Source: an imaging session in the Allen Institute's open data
# Inhibitory neurons in mouse visual cortex lean toward one grating, and pulse together when the mouse rests

A stationary pattern ought to be a dull thing for visual cortex. Yet in this patch of one mouse's primary visual cortex, the level of inhibitory activity depended on which way some motionless stripes were pointing, for as long as they stayed on the screen. Of 413 inhibitory neurons, 301 were more active under horizontal stripes and only 11 under vertical ones. The lean ran through every depth imaged and had not faded after 20 seconds.

The mouse then added an experiment of its own. It worked for 20 minutes and ignored the task for the remaining 40. The cells went on reporting the stripes much as before, but when the animal settled they pulsed together in brief bursts, nearly four times a second.

## The circuit and the experiment

Inhibitory neurons are a minority of cortical cells, and they control when and how strongly the excitatory majority fires. They come in several families. Parvalbumin cells inhibit the cell bodies of excitatory neurons, and somatostatin cells inhibit their dendrites. VIP cells mostly inhibit other inhibitory cells, and neurogliaform cells spread slow inhibition near the surface. All were eligible for labelling here with the calcium indicator jGCaMP8s, so no cell's family is known.

The Allen Institute imaged a 20-week-old male at eight depths, from 34 to 314 µm, in a column about 400 µm wide. This spans roughly layer 1 to the bottom of layer 2/3. Each depth was sampled about 11 times a second. Activity is given as the percentage by which fluorescence exceeds a cell's baseline (ΔF/F), and differences as percentage points. Some responses are scaled by the cell's own standard deviation (SD).

The mouse was at an early stage of learning a change-detection task. A static grating stayed on the screen and turned by 90 degrees, 323 times in the hour, at intervals of 7 to 78 seconds. A prompt lick earned water. "Horizontal" and "vertical" follow the usual convention for the logged angles, since the pictures themselves were not available.

In the first 20 minutes the mouse answered 58 of 64 test changes, typically in 0.45 s. It also licked on 3 of 10 sham changes and spoiled 209 trials by licking early. After drinking about 0.6 ml it stopped. It answered 1 of the next 231 test changes and did not lick for any of 23 free drops. It hardly ever ran, so movement here means rocking and shuffling on the wheel. In 143 of the late changes it neither moved, licked nor received water. These still trials give the cleanest view of vision alone.

## One orientation holds the whole population higher

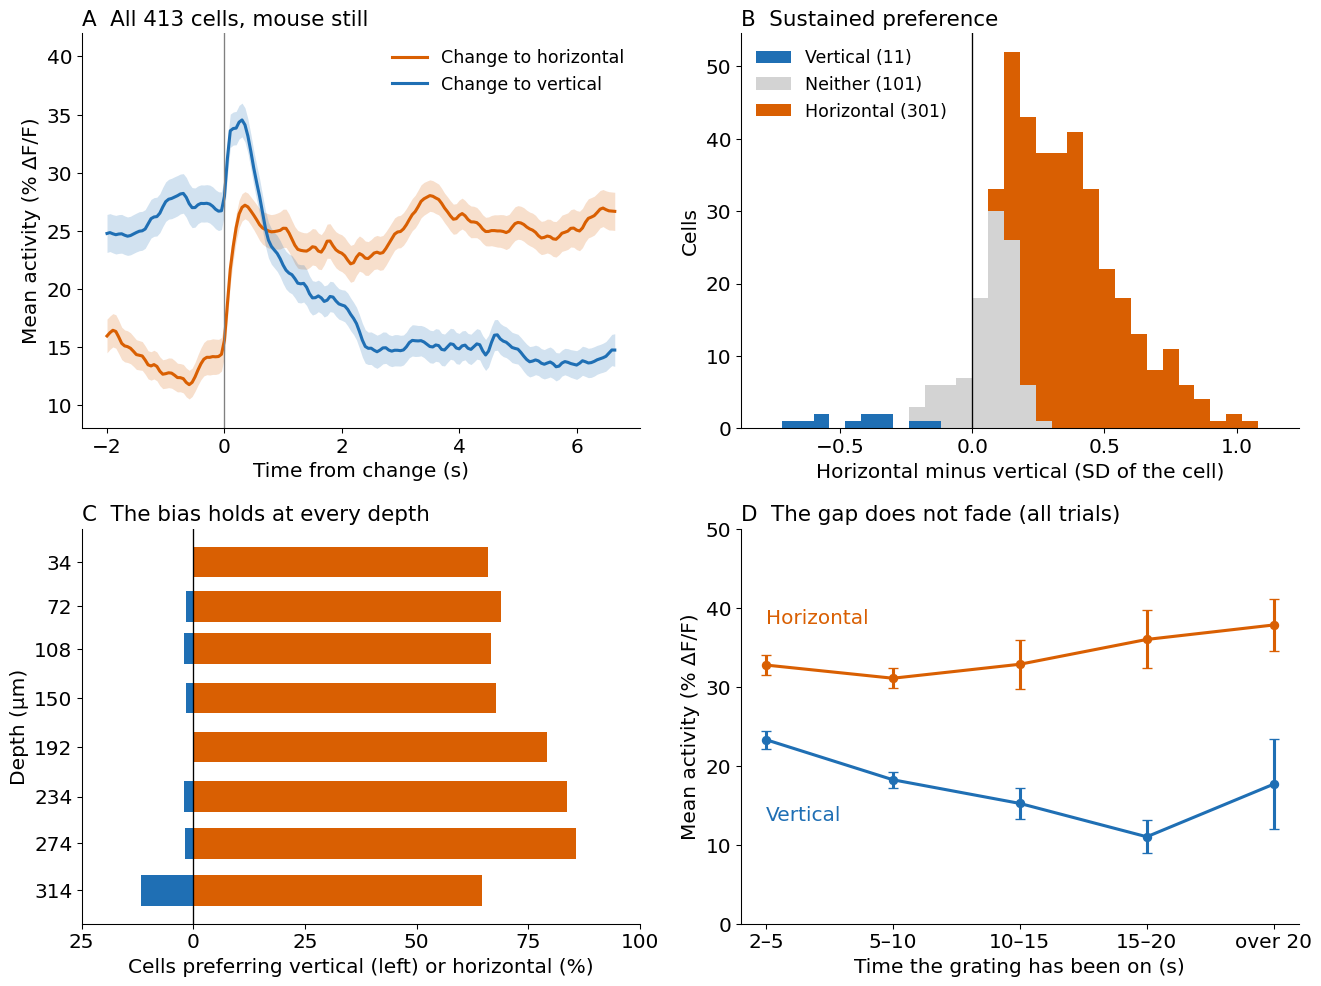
In still trials, from 2 to 6.5 s after a change, mean activity was 25% under horizontal stripes and 15% under vertical ones (panel A; shading and bars show standard errors). The gap was 10 points, with a 95% interval of 8 to 13. It took about three seconds to open fully. At each depth, 65 to 86% of cells reliably preferred horizontal. Six of the 11 dissenters lay at the greatest depth (panels B and C).

The gap did not wear off. Twenty gratings, most in the working period, stayed up well beyond 20 seconds, and past that point activity averaged 38% under horizontal and 18% under vertical (panel D). The pattern across cells, learned from other trials, still identified the orientation in all 20.

The bias was present in every quarter of the hour. Of the cells that preferred horizontal in the still mouse, 92% leaned the same way in the working mouse. The wheel moved equally under the two orientations. Stray screen light is an unlikely cause, because the difference scaled with the brightness of the tissue and nearly vanished in its darkest parts. The mesh of labelled fibres around the cells, the neuropil, shared the bias and may inflate the count. But with that signal subtracted in full, the split was still 237 to 19. Among the cells that stood out most brightly from their surroundings, it was 117 to 2.

Other work shows that parvalbumin cells in mouse visual cortex are broadly tuned to orientation (Znamenskiy et al., 2024), as expected of cells that pool many neighbours. Pooling suggests a mechanism. If the local excitatory input has a modest surplus for one pattern, every cell that sums it inherits the same surplus, and a small bias becomes a near-unanimous vote.

The source of that surplus is a guess. The input may truly favour horizontal contours. Or a horizontal edge may simply have lain across the part of the screen that this patch sees, while the vertical edges missed it. With no blank screen between gratings, suppression by vertical stripes is also possible. Receptive fields were not mapped, so the result should not be read as a rule for visual cortex at large.

## The cells share a common level but keep their own detail

Each orientation came in two versions, half a turn apart. This leaves the direction of the stripes alone and can only alter where the light and dark bars fall. Both horizontal versions held the population higher (27% and 23%) than both vertical ones (17% and 12%).

Even so, 150 cells distinguished the two horizontal versions, with 107 favouring one and 43 the other. Another comparison found 130 cells that distinguished the two vertical versions. On held-out trials, the population identified the horizontal version every time and the vertical version 96% of the time. Seconds after anything had moved on the screen, these cells still carried more than orientation. Each probably samples a limited and slightly different part of the image.

The common level also wandered. While the mouse sat still before an unchanging grating, one shared fluctuation carried 32% of the second-to-second variance, and 98% of cells followed it in the same direction. Its typical swing, about 10 points, was as large as the orientation gap. The mean level alone therefore gave the orientation on only 76% of still trials, whereas the pattern across cells gave it on 99%.

The cells most swayed by this wandering tended to have the largest horizontal preference (correlation 0.54, or 0.36 with preference taken from the working period). Horizontal stripes seem to push the network along a path it already travels, perhaps through the same shared excitatory input. Eye movements across the stripes or covert arousal could contribute, and no eye recordings were available. Against arousal, the cells most excited by movement were no more biased than others (correlation −0.12).

## A change is announced most strongly at depth

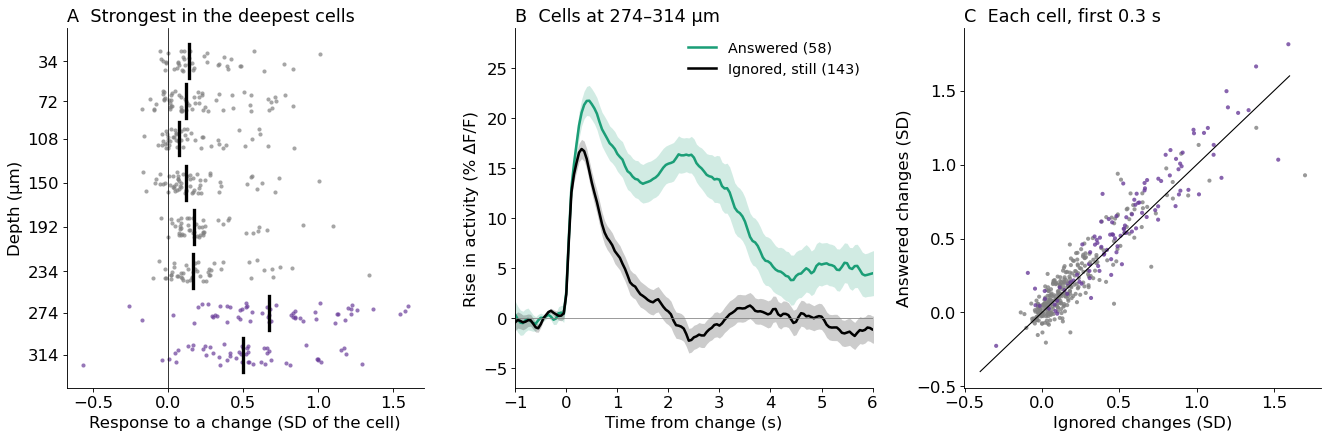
On top of the sustained level, each change produced a brief surge. It began within a tenth of a second, peaked at 0.3 s and had halved by about 0.7 s. Nearly three quarters of the cells rose reliably and only 13 fell. In 182 cells the surge appeared for both directions of change. A turn to vertical thus lifted the population for about half a second before dropping it below where it had started.

Unlike the sustained bias, the surge depended sharply on depth (panel A; black bars are medians). At 274 and 314 µm, 59% of cells responded strongly, meaning by more than half their SD. Only 15% of the shallower cells did. The median rise was 13 points in the deep cells and 4 in the rest, and the contrast survived full subtraction of the neuropil. The size of a cell's surge said little about its sustained preference (rank correlation 0.14).

Thalamic input is known to be densest in layer 4, just beneath these cells. The deep responders are plausibly parvalbumin and somatostatin cells recruited by the first volley of rising excitation. That identity is a guess from depth and timing.

## The first response survives the mouse's indifference

Early in training, one might expect a change that earns water to strike the circuit harder than one that is ignored. At first it did not. In the first 0.3 s, before most licks, the population rose by 8.6 points on answered changes and 8.0 on ignored ones. The difference lay between −1.7 and +3.0 points, so a modest boost remains possible. The same cells responded in the same proportions (correlation 0.94; panel C). The sustained orientation gap was also about 10 points in both periods.

The two kinds of trial parted later (panel B shows the deep cells). After an answered change, a second wave crested at about 2.5 s. From 2 to 3.5 s the whole population stood about 15 points above its starting level, against zero after ignored changes. The mouse was finishing its drink and shifting on the wheel then, so this wave cannot be called a reward signal. Free drops that went unlicked gave an intermediate and uncertain rise of 8 points.

The mouse's failure to respond was therefore not a failure of the change to reach these cells. The early surge is probably set by the visual pathway, while the decision to act on it is made elsewhere.

## At rest, the population pulses at 3.8 Hz

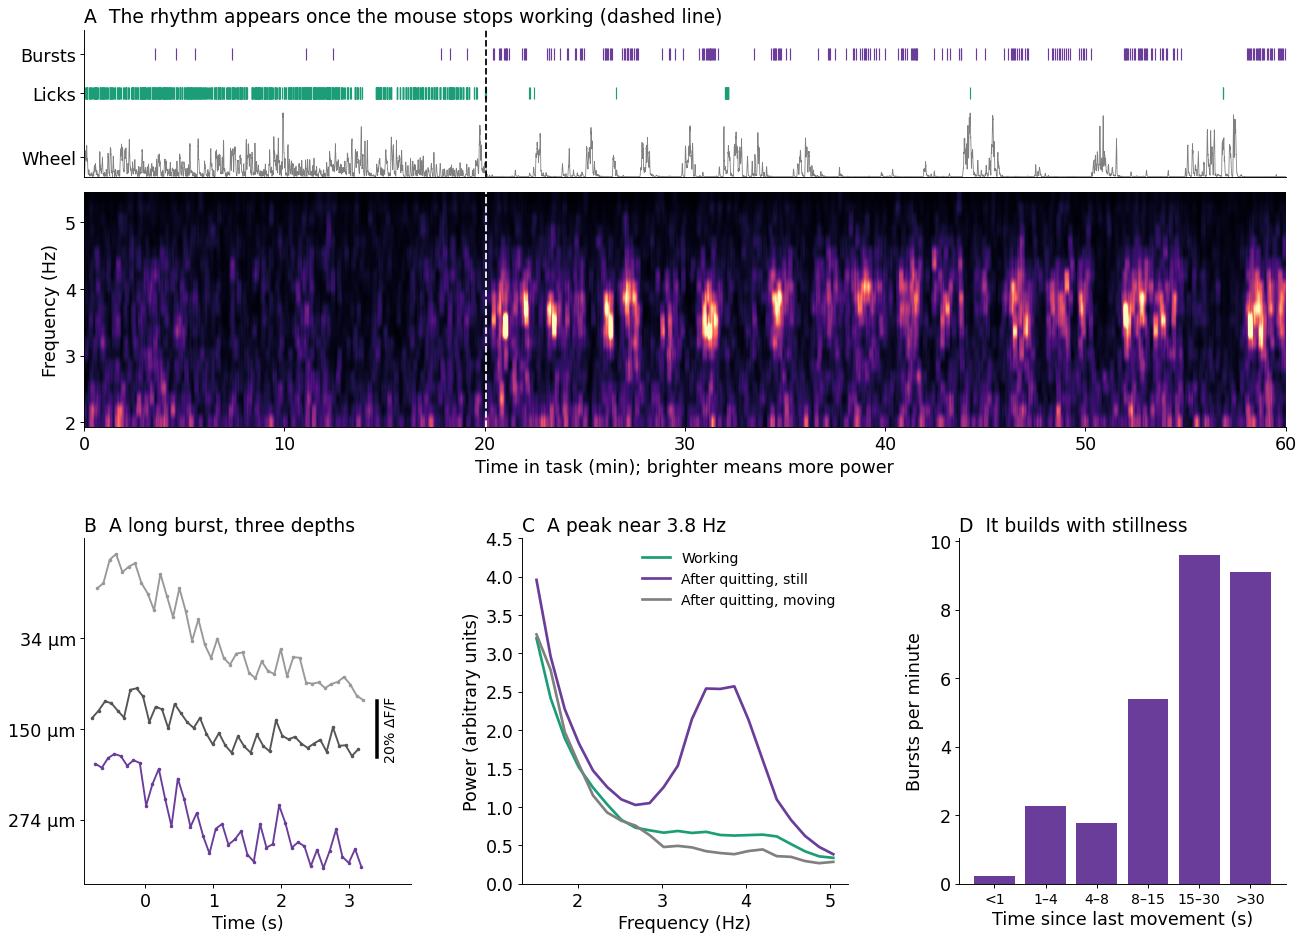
Average activity was 25% before the end of work and 28% after, on a baseline that itself crept up by a tenth, through drift or a real slow rise. Its timing changed a great deal. About 25 seconds after the last reward of the working period, the population began to oscillate in short bursts (panels A and B). A cycle lasted about 265 ms and a typical burst about 0.8 s. Power near this frequency was 3.5 times higher in the still mouse than in the working mouse, which showed no clear peak (panel C).

Bursts, defined as at least half a second of oscillation above the top 1% of working levels, came eight times a minute during stillness. None began in five minutes of movement. They needed time to return after the mouse stirred, running at about two a minute in the first 1 to 8 seconds and nine a minute after 15 seconds (panel D).

This complicates the link to quitting, because the working mouse never kept still for longer than 15 seconds. Pauses of 1 to 8 seconds did hold more bursts after quitting (16 in 7.8 minutes) than before (2 in 6.7). But prolonged stillness may be most of the explanation.

Nearly the whole population took part. In all, 390 cells kept time with cells at other depths, and 345 still did with the neuropil fully subtracted. Locking was tightest below 200 µm, where median coherence during strong oscillation, on a scale from 0 to 1, was 0.55, against about 0.3 above. Brain motion from breathing should brighten some cells and dim others, yet 386 of the 390 rose and fell together. The small delays between successively scanned depths also matched a true 3.8 Hz wave, and not a faster heartbeat disguised by slow sampling.

A change of grating interrupted the rhythm and then provoked it. Strong oscillation filled 7% of the first second after a change, 22% of the next two seconds, and 11% of the time once the grating was long established.

Electrical recordings describe a 3–6 Hz rhythm in mouse visual cortex that favours quiet waking, is blocked by movement and visual stimulation, and rebounds when a stimulus ends. It is thought to arise in the loop between thalamus and cortex, and has been likened to human alpha (Senzai et al., 2019). The bursts here are very probably that rhythm, seen cell by cell in the inhibitory population.

The rhythm is reported to weaken visual responses in excitatory cells. Here the deep inhibitory cells showed no clear effect. They rose further after strongly rhythmic moments (18 against 14 points), but they also started lower, and from equal starting levels the difference vanished.

## Small movements outweigh the stripes and divide the cells

After quitting, the mouse broke its rest with bouts of shuffling. These raised mean activity from 20% to 53%, about three times the orientation gap. They excited 318 cells and suppressed 41, about half of which dimmed even with no neuropil subtracted. The suppressed cells were mostly superficial: 31 lay at 150 µm or above, where they made up 15% of cells. Each cell's reaction was stable between the two halves of the idle period (correlation 0.92).

The two extremes related differently to the rhythm. Cells suppressed by movement locked to it more tightly (coherence 0.45) than the cells most excited by movement (0.28). Bugeon et al. (2022) found the same trade-off among molecularly identified inhibitory types, with parvalbumin basket cells favouring the oscillating state and most VIP cells favouring running. This mouse shows the division without running.

Wheel motion itself was not the whole cause. At the same slow speed of 1 to 2 cm/s, activity averaged 33% during work and 50% afterwards, while motionless moments differed by only 6 points. A movement that ends a long rest may come with a larger surge of arousal than one more fidget in an alert animal. The late movements may also have been of a different kind.

## Cells that barely noticed the changes erupted when the grating ended

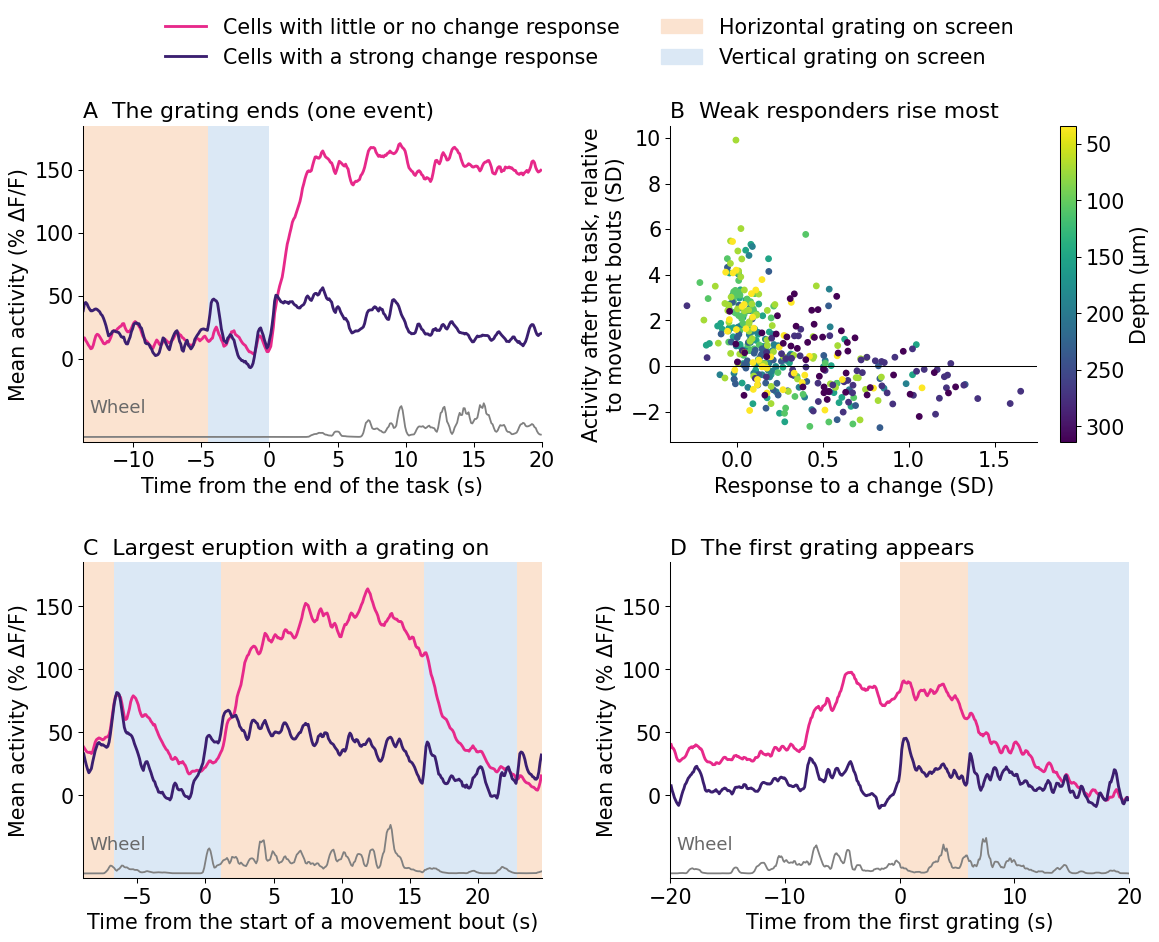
When the task finished, imaging continued for 20 seconds. The 138 cells with little or no surge at changes, 112 of them above 200 µm, climbed from 10% to 146% within three seconds, before the wheel moved. They stayed near 150% as the mouse began to shuffle (panel A). Across the population, 93 cells were more active over the last 14 seconds than in any equally long stretch of the task.

The 110 strong change responders did something else. They rose briefly, then settled at 24%, below their 35% during movement bouts. The weaker a cell's response to changes, the more it gained once the grating was gone (correlation −0.50; panel B).

The weak responders could also erupt with a grating in full view. Movement bouts took them to 65% on average, but one bout held them at 133% for 14 seconds (panel C). They passed 100% on 16 occasions during the task, mostly under horizontal stripes, which 94 of the 138 preferred. Nor was the absence of a grating enough. Before the task they sat near 33%, then rose to about 80% as the mouse fidgeted, and the first grating did not promptly bring them down (panel D).

Few cells were truly idle. Only 28 showed neither a reliable change response nor an orientation preference. Of those, 24 were modulated by movement, and as a group they rose by about two SDs when the grating ended.

Other work shows that high-contrast gratings suppress many VIP cells (Millman et al., 2020), that gratings suppress the Sncg family of inhibitory cells, and that both families favour aroused states (Bugeon et al., 2022). A reasonable guess is that the weak responders include such cells, and that the ending combined a jolt of arousal with release from the last, vertical grating. This is the least secure finding. The task ended only once, what the screen then showed was not logged, and a change in brightness could have contributed.

## What this patch of cortex shows

In one mouse on one day, inhibitory neurons combined signals on very different time scales. A brief surge, strongest at depth, marked each change. A sustained level, shared across depths, reflected the standing image for tens of seconds. Both persisted when the animal stopped responding, while rest and movement switched the same cells between rhythmic and strongly active states. Excitatory cells were not recorded, so whether the extra inhibitory activity under horizontal stripes quietened the cortex or merely matched extra excitation remains open.

